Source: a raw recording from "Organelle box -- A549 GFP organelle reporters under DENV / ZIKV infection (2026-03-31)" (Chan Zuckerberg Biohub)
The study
Live A549 human lung adenocarcinoma cells, each well carrying one GFP-tagged organelle marker, were imaged every 6 h on a spinning-disk confocal as uninfected, Dengue-infected or Zika-infected wells. The collection records organelles and cell shape over time under these conditions.

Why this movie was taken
It is one of nine Zika fields (well D6) with this marker; uninfected fields (wells A6, B6) and Dengue fields (well C6) are the comparisons. It was not chosen for what it shows and may be uneventful. Left: GFP-RAB11A, a recycling endosome marker, as a maximum projection that may not span the cells' whole depth, shown with gamma 0.7; the brightest parts can saturate. Right: label-free phase of the same field, one plane. Scale 0.352 µm per pixel. There are only 4 frames, at 0, 6, 12 and 18 h after the first; filming began a few hours after virus was added (exact delay and dose not given). No channel reports which cells are infected. Cells can move, divide or detach unseen between frames. Bleaching, drift and focus are uncorrected. Fields of one well may overlap and are not independent replicates.

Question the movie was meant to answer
Do RAB11A distribution or brightness, or the cells' shape and number, change over 18 h in a Zika-exposed well, and does any change differ from the uninfected wells?

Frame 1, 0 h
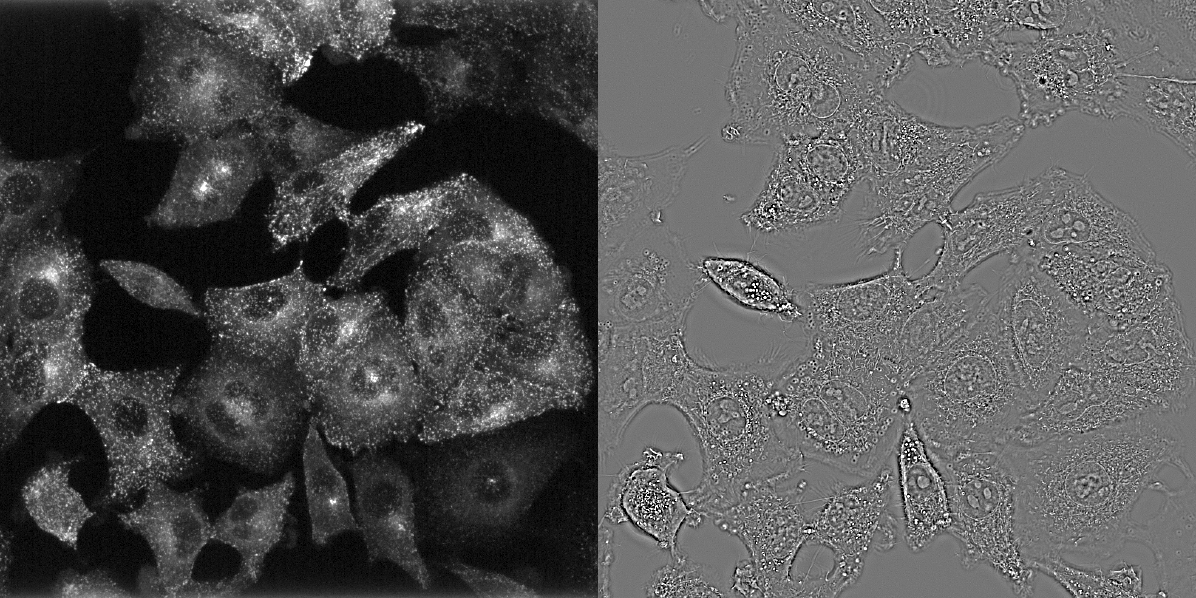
These A549 lung epithelial cells are recycling membrane. Endocytosed receptors and adhesion proteins pass into RAB11A endosomes, and RAB11A in its GTP-bound form recruits motor adaptors and tethers that carry them back to the surface. In other cells, these endosomes gather around the centrosome on microtubules and move outward to supply edges and junctions.

Both pools are visible now. Fine GFP-RAB11A puncta fill the cytoplasm and spare the nuclei, while many cells hold a brighter cluster beside the nucleus, in a few a single compact spot, probably the pericentrosomal recycling compartment. The small island bordering the upper-left gap holds two nuclei and two such clusters, so it is probably two joined cells. Puncta also crowd both tips of one elongated cell and the free margin of the large patch, consistent with delivery to protruding edges, though thickness may add to the signal. The smoother haze probably combines cytosolic RAB11A with unresolved vesicles. Brightness differs between neighbours, likely reflecting expression and thickness.

Most cells are flat and spread in a subconfluent sheet with open gaps; a few are compact and strongly refractile, which could mean rounding, weak attachment or stress. Zika replicates on ER membranes and may alter trafficking, but hours after exposure nothing here identifies infected cells. This frame is therefore the starting point, not an untreated baseline.

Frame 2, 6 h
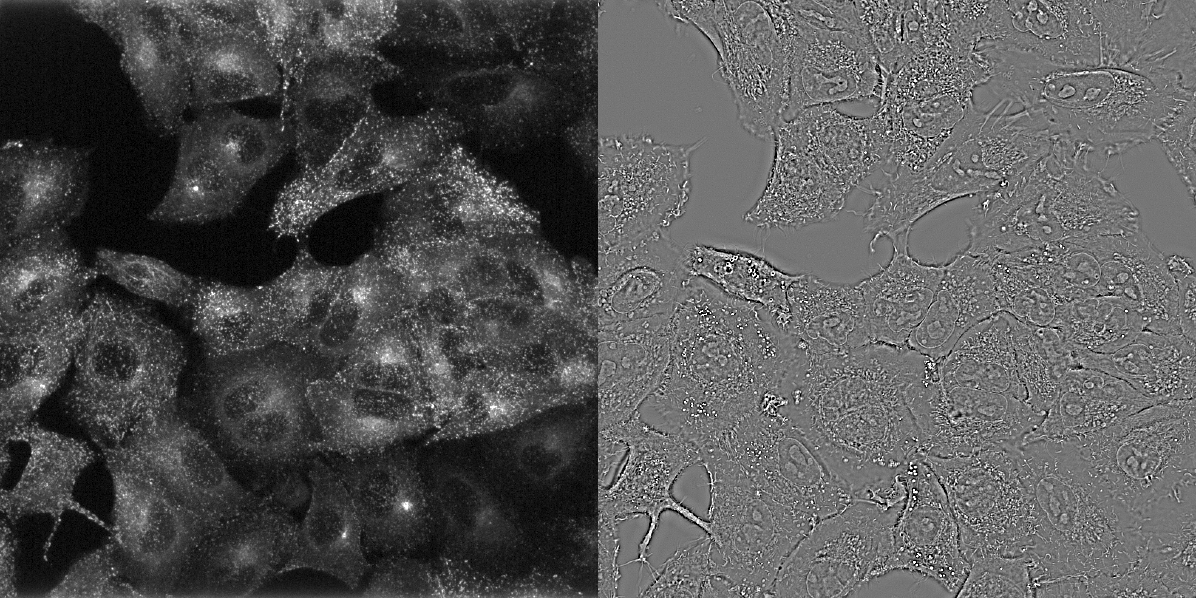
The cells are spreading and closing the sheet, while RAB11A keeps its two pools, one beside the nucleus and one dispersed. Cells with detectable RAB11A now cover about 75% of the field, up from about 63%; most gaps along the lower part have narrowed or closed, and the large patch now meets its upper neighbours. Migration and spreading probably account for this; divisions could have added cells unseen.

The compact cell at the lower-left edge has flattened and put out branching processes containing RAB11A puncta, and the wedge-shaped cell below the patch also seems flatter. This weakens my earlier suggestion of stress or poor attachment, since both could have been re-adhering.

What is probably the same elongated cell keeps puncta crowded at the end facing the gap, about as densely as before, but its other tip has broadened against neighbours and lost its crowding. This fits recycling traffic continuing toward a free, protruding edge and easing where contact forms, though six hours hides the route.

No uniform dispersal, clumping or loss of RAB11A appears. Nothing here separates a Zika effect from ordinary culture growth, since uninfected fields of the same experiment also fill in over these six hours.

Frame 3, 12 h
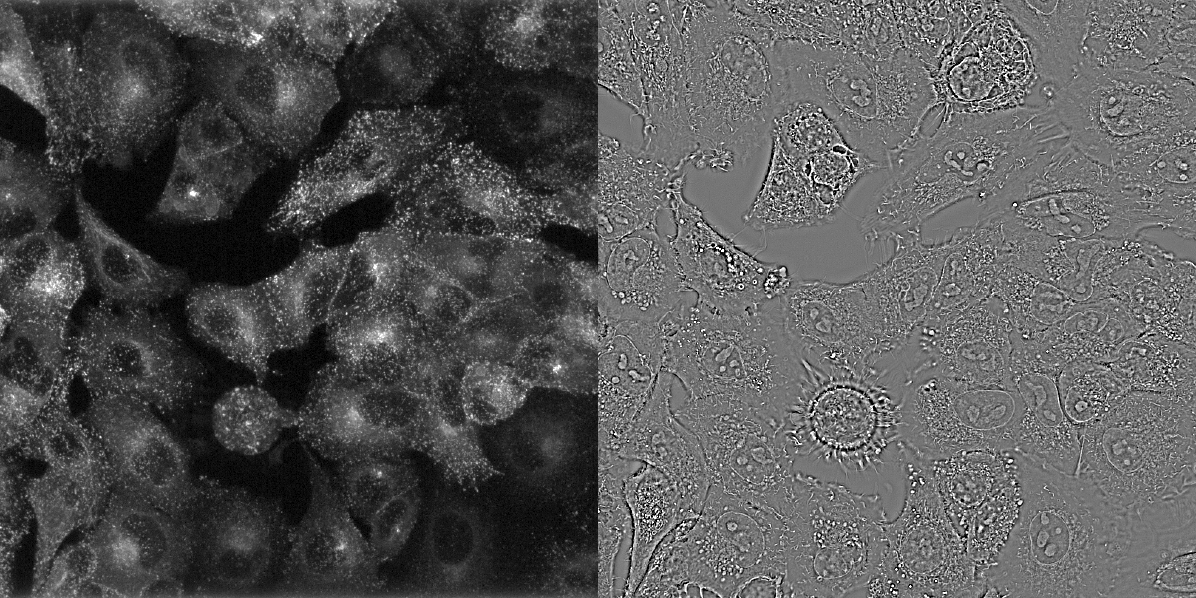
The sheet is remodelling through division and migration, while a few cells turn thick and vacuolated. Cells from above have advanced into the upper-left gap, and new spaces open below centre. There, where a large cell with two nuclei lay at 6 h, a sphere about 24 µm across sits ringed by retraction fibres, its RAB11A puncta scattered with no clear cluster. This is probably mitotic rounding. In HeLa cells the RAB11 effector FIP3, which positions recycling endosomes, is cytosolic until metaphase ends (PMC3310825); without visible chromosomes, detachment or damage remains possible.

Nearby, the cell that held one bright RAB11A spot at 6 h is replaced by two, each with its own spot and a RAB11A-lined boundary between them, so it has probably divided.

The gap pair is thicker. One of its two RAB11A clusters is gone, a straight RAB11A-lined contact crosses it, smooth oval RAB11A bodies have appeared, and clear crescents surround a rounded inner mass. A cell near the top now bulges with clear compartments around its own rounded mass. Zika can induce ER-derived vacuoles (PMC6971992), but these outlines alone do not establish infection.

The slender cell has spread, and its RAB11A strands curve around the nucleus, as at 6 h, probably carriers or tubules along microtubules. Elsewhere, both pools persist.

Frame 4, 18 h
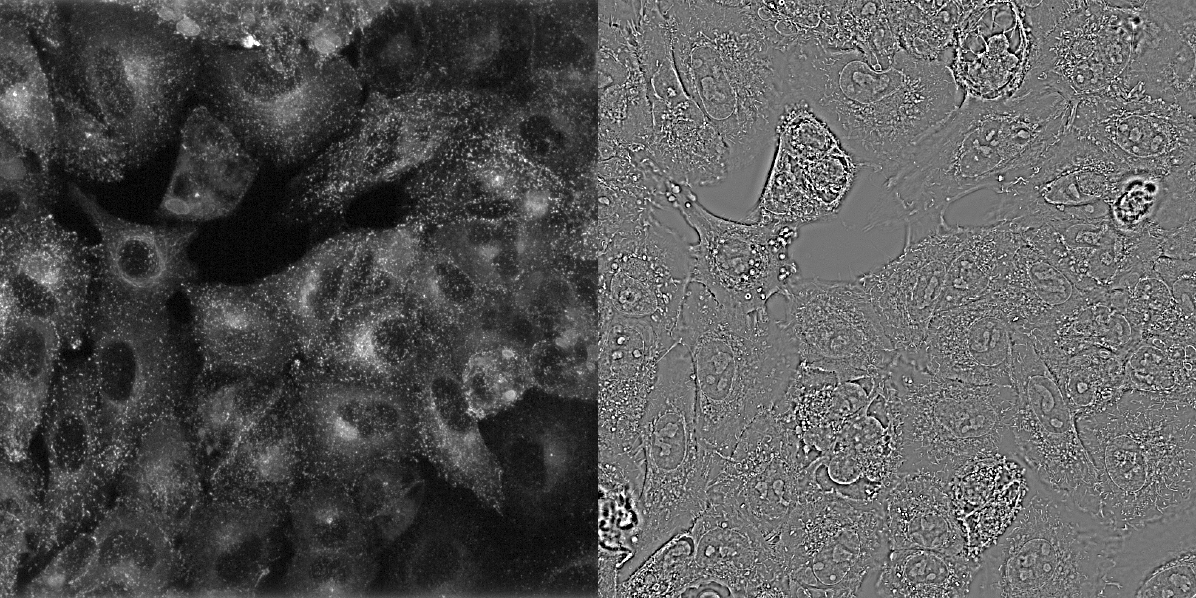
The sheet has closed further, to about 87% cover, with signs of completed divisions beside cells that are becoming compact or vacuolated. Where the sphere stood, a thick, lobed mass spans a RAB11A-lined boundary, with a RAB11A haze or cluster on each side. Two daughters re-spreading after mitosis would explain this, and a parent with two nuclei might explain the extra lobes, though overlap or damage remains possible. At the lower edge the wedge cell's single nucleus has given way to two abutting ones, with RAB11A clusters at opposite poles and a faint boundary between: probably another division, unless a neighbour moved in. The earlier daughter pair has become compact and refractile, and its spots are dimmer.

The slender cell has put out several processes, and its RAB11A strands now encircle the nucleus, probably rearranged along microtubules. The elongated cell's tip is less crowded with puncta, although focus or bleaching could contribute.

The gap pair has lost its straight boundary, and its remaining RAB11A spot has shrunk to about a quarter of its area but is still there, beside a larger rimmed oval body. Similar smooth RAB11A bodies, roughly 3 to 9 µm long, now appear in the top cluster and in a rounded cell of the patch. They could be blebs, engulfed material or RAB11A-coated vacuoles. The top cell's clear compartments persist, and new refractile bodies may be dying cells. Zika could cause such changes, but so can stress.

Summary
RAB11A endosomes return internalised membrane and receptors to the surface, from a juxtanuclear pool and from dispersed carriers. At 0 h both pools are present in a subconfluent sheet, with puncta crowded at some free edges, including both tips of an elongated cell. By 6 h the cells have spread and narrowed most lower gaps. A compact cell has flattened and put out processes, and the elongated cell keeps its crowding only at the gap-facing end, so delivery probably follows free, protruding edges.

By 12 h cells have advanced into the upper-left gap. A large cell with two nuclei has probably rounded for mitosis, scattering its puncta, and a neighbouring cell has probably already divided into two, each with its own RAB11A spot. At 18 h a lobed, RAB11A-divided mass stands where the sphere was, and the wedge cell has probably divided too. The slender cell has ringed its nucleus with RAB11A. From 12 h a cell near the top holds clear compartments, the gap pair thickens and carries smooth oval RAB11A bodies, and by 18 h similar bodies lie in other cells and new refractile bodies may be dying cells. Most cells still keep both pools.

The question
Partly. RAB11A distribution changes in individual cells, but no field-wide dispersal, clumping or loss appears. Mean signal over covered area fell about 14% in 18 h and density of detected puncta about 10%. In four uninfected fields, two from each of two wells, signal changed by −11 to +2% and puncta by 0 to −5%; another Zika field gave −11% and −5%. With so few fields, and bleaching, focus and thickness uncorrected, this is no clear Zika effect.

Cells with detectable RAB11A cover 63, 75, 80 and 87% of the field over time; uninfected fields, which began sparser or equally full, gained 31 to 36 points, so filling is not arrested here. A rough single hand count of visible nuclei rises from about 35 to about 50, from division and probably migration. Mitotic-looking spheres and thick refractile cells also occur without virus. Sharply outlined RAB11A bodies and cells with large clear compartments were not as evident in the uninfected fields, but this comparison was small and unblinded. The movie cannot say which cells are infected.

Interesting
1. The gap pair starts with two RAB11A clusters, has one at 12 h, and at 18 h keeps a spot of about a quarter of the 12 h area while oval RAB11A bodies form. Its recycling compartment may be breaking up, or the centrosomal cluster of one cell may be hidden or lost. Confidence is high for the shrinkage, low for the cause. Frequent z-stacks with centrosome and lysosome markers, then Zika envelope staining, would test this.

2. The slender cell's curved RAB11A strands (6 and 12 h) become a perinuclear ring (18 h). Carriers may follow reorganised microtubules, or a virus-altered ER might contribute. Confidence is moderate for the pattern, low for the mechanism. Tubulin and ER labelling, nocodazole and viral staining would separate these.

3. Smooth oval RAB11A bodies, roughly 3 to 9 µm long, appear at 12 to 18 h in the gap pair, the top cluster and a rounded patch cell whose nucleus shows in phase. Several have their own phase outline. Their even filling suggests blebs or engulfed cytoplasm rather than fluid vacuoles, though a projection merges layers. Confidence is moderate that they are real bodies, low for identity or any link to Zika. Membrane-labelled z-stacks, lysosome and viral markers, and blinded counts across all wells would decide.

